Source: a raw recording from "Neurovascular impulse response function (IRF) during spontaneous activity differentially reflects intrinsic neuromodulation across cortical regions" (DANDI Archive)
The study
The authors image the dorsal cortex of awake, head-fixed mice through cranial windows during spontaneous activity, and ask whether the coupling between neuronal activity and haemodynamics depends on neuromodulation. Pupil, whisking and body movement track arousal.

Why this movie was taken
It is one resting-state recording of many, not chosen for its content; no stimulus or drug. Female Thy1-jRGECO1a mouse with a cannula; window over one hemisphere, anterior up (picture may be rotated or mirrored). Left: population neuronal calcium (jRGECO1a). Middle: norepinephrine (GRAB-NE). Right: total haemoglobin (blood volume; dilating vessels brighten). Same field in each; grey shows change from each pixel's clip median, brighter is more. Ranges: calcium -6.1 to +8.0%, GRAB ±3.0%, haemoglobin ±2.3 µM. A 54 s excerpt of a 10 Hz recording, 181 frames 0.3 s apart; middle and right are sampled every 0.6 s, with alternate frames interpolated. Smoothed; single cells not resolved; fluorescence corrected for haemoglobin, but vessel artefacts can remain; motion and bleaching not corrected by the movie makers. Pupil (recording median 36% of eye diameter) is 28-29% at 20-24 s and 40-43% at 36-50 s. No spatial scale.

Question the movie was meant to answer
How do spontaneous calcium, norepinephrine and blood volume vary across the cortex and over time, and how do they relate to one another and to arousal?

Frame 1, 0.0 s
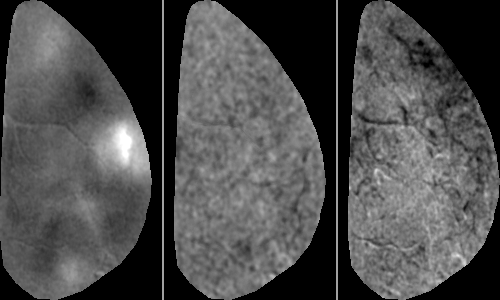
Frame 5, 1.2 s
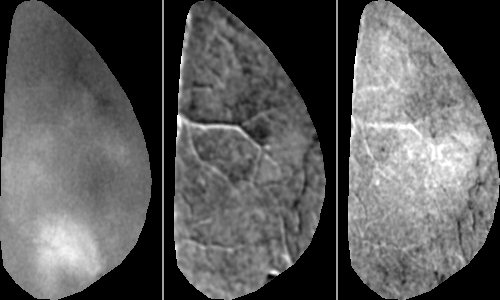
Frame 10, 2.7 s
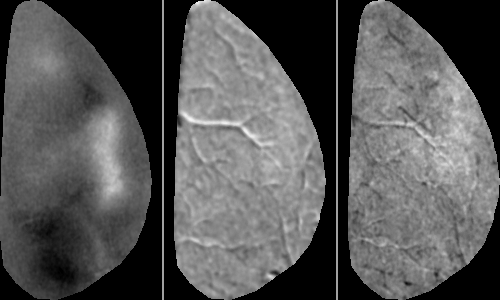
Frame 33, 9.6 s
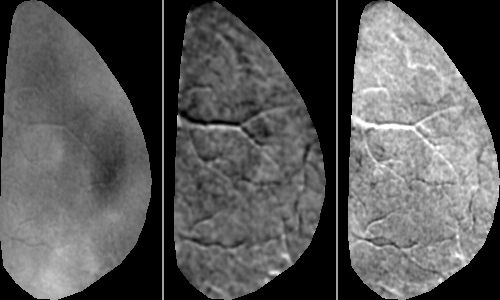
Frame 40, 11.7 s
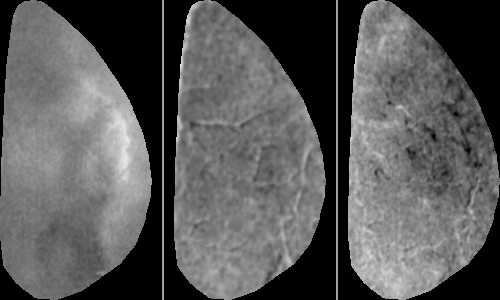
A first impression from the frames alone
A fixed frontolateral population and lateral somatosensory cortex behave as a push-pull pair. One small frontolateral site recurs at nearly the same place. It fires while lateral cortex is low at 12.3, 27.3, 29.1, 32.4 (slightly more lateral) and 47.1 s. The same neighbourhood is below its median when lateral cortex fires at 0.0, 2.7, 9.0 and 54.0 s, and weakly at 44.7 s. The notes list these events singly but do not link them as a pair with both polarities. The relation is not absolute: both are raised at 21.6 s, and the 19.5 s arc recruits both. Its position could suit orofacial or anterolateral motor cortex, which is a guess. Candidate causes are competition through inhibition or thalamus, alternation of orofacial and whisker networks, or one wave reaching the two sites about half a cycle apart. The frames were chosen, not randomly sampled, so the pattern could be partly selection.

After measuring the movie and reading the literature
Two cortical spots show no overall push-pull
A small frontal spot and a patch of lateral cortex in a resting mouse look opposed in eight of ten hand-picked moments, but over the whole 54-second movie they are almost independent, and in four other clips they tend to rise together.

First, what could not be tested: silencing, atlas registration, jaw and lick alignment, the full ten-minute run, and lags below 0.3 s. The tests that could be run on raw signals came out against a push-pull pair.

Seen: a small frontolateral patch recurs within two pixels in 4 of the 5 named events; 32.4 s is a different spot. Opposition is clear in 8 of 10 listed frames, in focal, non-vessel-shaped signals.

The link fails over the movie. The ten chosen frames give r -0.69, the other 171 +0.24. Lateral cortex is below its median in 7 of 16 frontolateral peaks, and the patch is below its median in 5 of 17 lateral peaks, about what independence or mild sharing would give. Strongly opposite states are no more common than in circular shifts; both-high states are (12 against 4.5).

The overall r of +0.17 should not be read as firm positive coupling. It falls to +0.06 without the brain-wide burst at 33.5-39 s and -0.04 without the most globally active fifth of frames. Near-independence is the careful description for this clip. Negative values do appear when the global mean is regressed out (-0.21) or held in its middle half (-0.20), and given anteromedial frontal cortex (-0.15). The first two can be created by conditioning on a mean containing both sites, the third was chosen afterwards, and other references give -0.07 to +0.13. An injected antagonism of 0.8 SD would be seen, 0.5 SD would not, so a weak one is not excluded.

Four other calcium clips, from this mouse and two more, all have positive zero-lag r, +0.34 to +0.79. The exception to report is a lagged -0.22 at 1.8 s in this mouse's second resting clip (P 0.04, uncorrected).

In 3 of 3 clips of this mouse, lateral cortex goes with a more distant anteromedial frontal patch (r +0.62 to +0.76) more than with the frontolateral patch; the other two mice do not clearly show it. By inference this resembles the known barrel-motor pairing (PMC5328594). Orofacial suppression after whisker input is known only here as learned and evoked (PMC8285666).

Could processing produce the finding? Median subtraction sets which frames count as high or low but cannot change correlations. Averaging over regions, smoothing and 3.3-fold temporal thinning could blur fast sequences, and a 54 s excerpt is short. Choosing frames is sufficient to produce the apparent pair. Mechanism is untested.

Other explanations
1. Weak opposition beneath shared drive (about 8%). For: r -0.21 after global regression, -0.21 partial on the global mean, -0.20 in the middle half of global activity, partial on M -0.15, below all 162 shifts; other6 gives -0.15 after global regression and -0.11 in its middle half. Against: holding constant a mean that contains both sites can create negative values; M was chosen post hoc; other references give -0.07 (distant), +0.09, +0.13, 0.00; after global regression the other three are +0.18, -0.07, +0.33, and partial on M is positive in 4 of 4 other movies.
2. Strong mutual inhibition or thalamic competition (about 2%). Raw results and the positive control argue against it; silencing cannot be done here.
3. Travelling wave half a cycle apart (about 3%). For: delayed opposite values around F and L troughs, other6 -0.22 at +1.8 s. Against: no consistent lag over 5 movies. Anything faster than 0.3 s is untestable.
4. Intermittent opposition. Two of six 9-s windows are -0.29, but the shift-null minimum averages -0.37, P 0.74.
5. Whisking/orofacial alternation. No jaw or lick data; in 27 two-second bins whisking correlates +0.14 with F, +0.34 with L and -0.16 with F minus L, too coarse to decide.
6. Imaging artefact. Unlikely for single events, which are focal and not vessel-shaped.

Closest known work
Nearest: PMC5328594 (opened at passages). Barrel-cortex spikes are linked to widefield calcium signals in barrel and motor cortex, matching axonal projections. Same: lateral cortex co-active with a distant frontal site. Differs: spike-triggered maps, no opposed frontolateral site.
PMC8285666 (opened at passages): whisker stimulus followed by transient reduction in orofacial tjS1/tjM1, selective to hit trials of expert mice. Same: the guessed kind of opposition. Differs: evoked, learned, subsecond.
PMC4923135 (not opened, abstract only): global signal regression may introduce spurious negative correlations (fMRI).
PMC6284571 (opened at passages): says global signal regression is typical in resting FC; no opposed pair in those passages.
Left as new: nothing established.

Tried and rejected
ROI placements (4,800 pairs, none negative), high-pass filtering (+0.16, +0.15), lags with max-statistic, five reference regions plus the global mean, global regression, sliding windows, peak/trough averages, threshold counts with shift nulls, injected antagonism, removal of high-global frames, averaging to 0.6 s (+0.22) and 1.5 s (+0.15). A focal-maximum search flagged 176 of 181 frames and was too permissive to count F events. All-pairs scan: minimum r -0.01 here and -0.33 in other4 (11.6% of pairs negative), so real negative raw pairs can be detected, though not this pair.

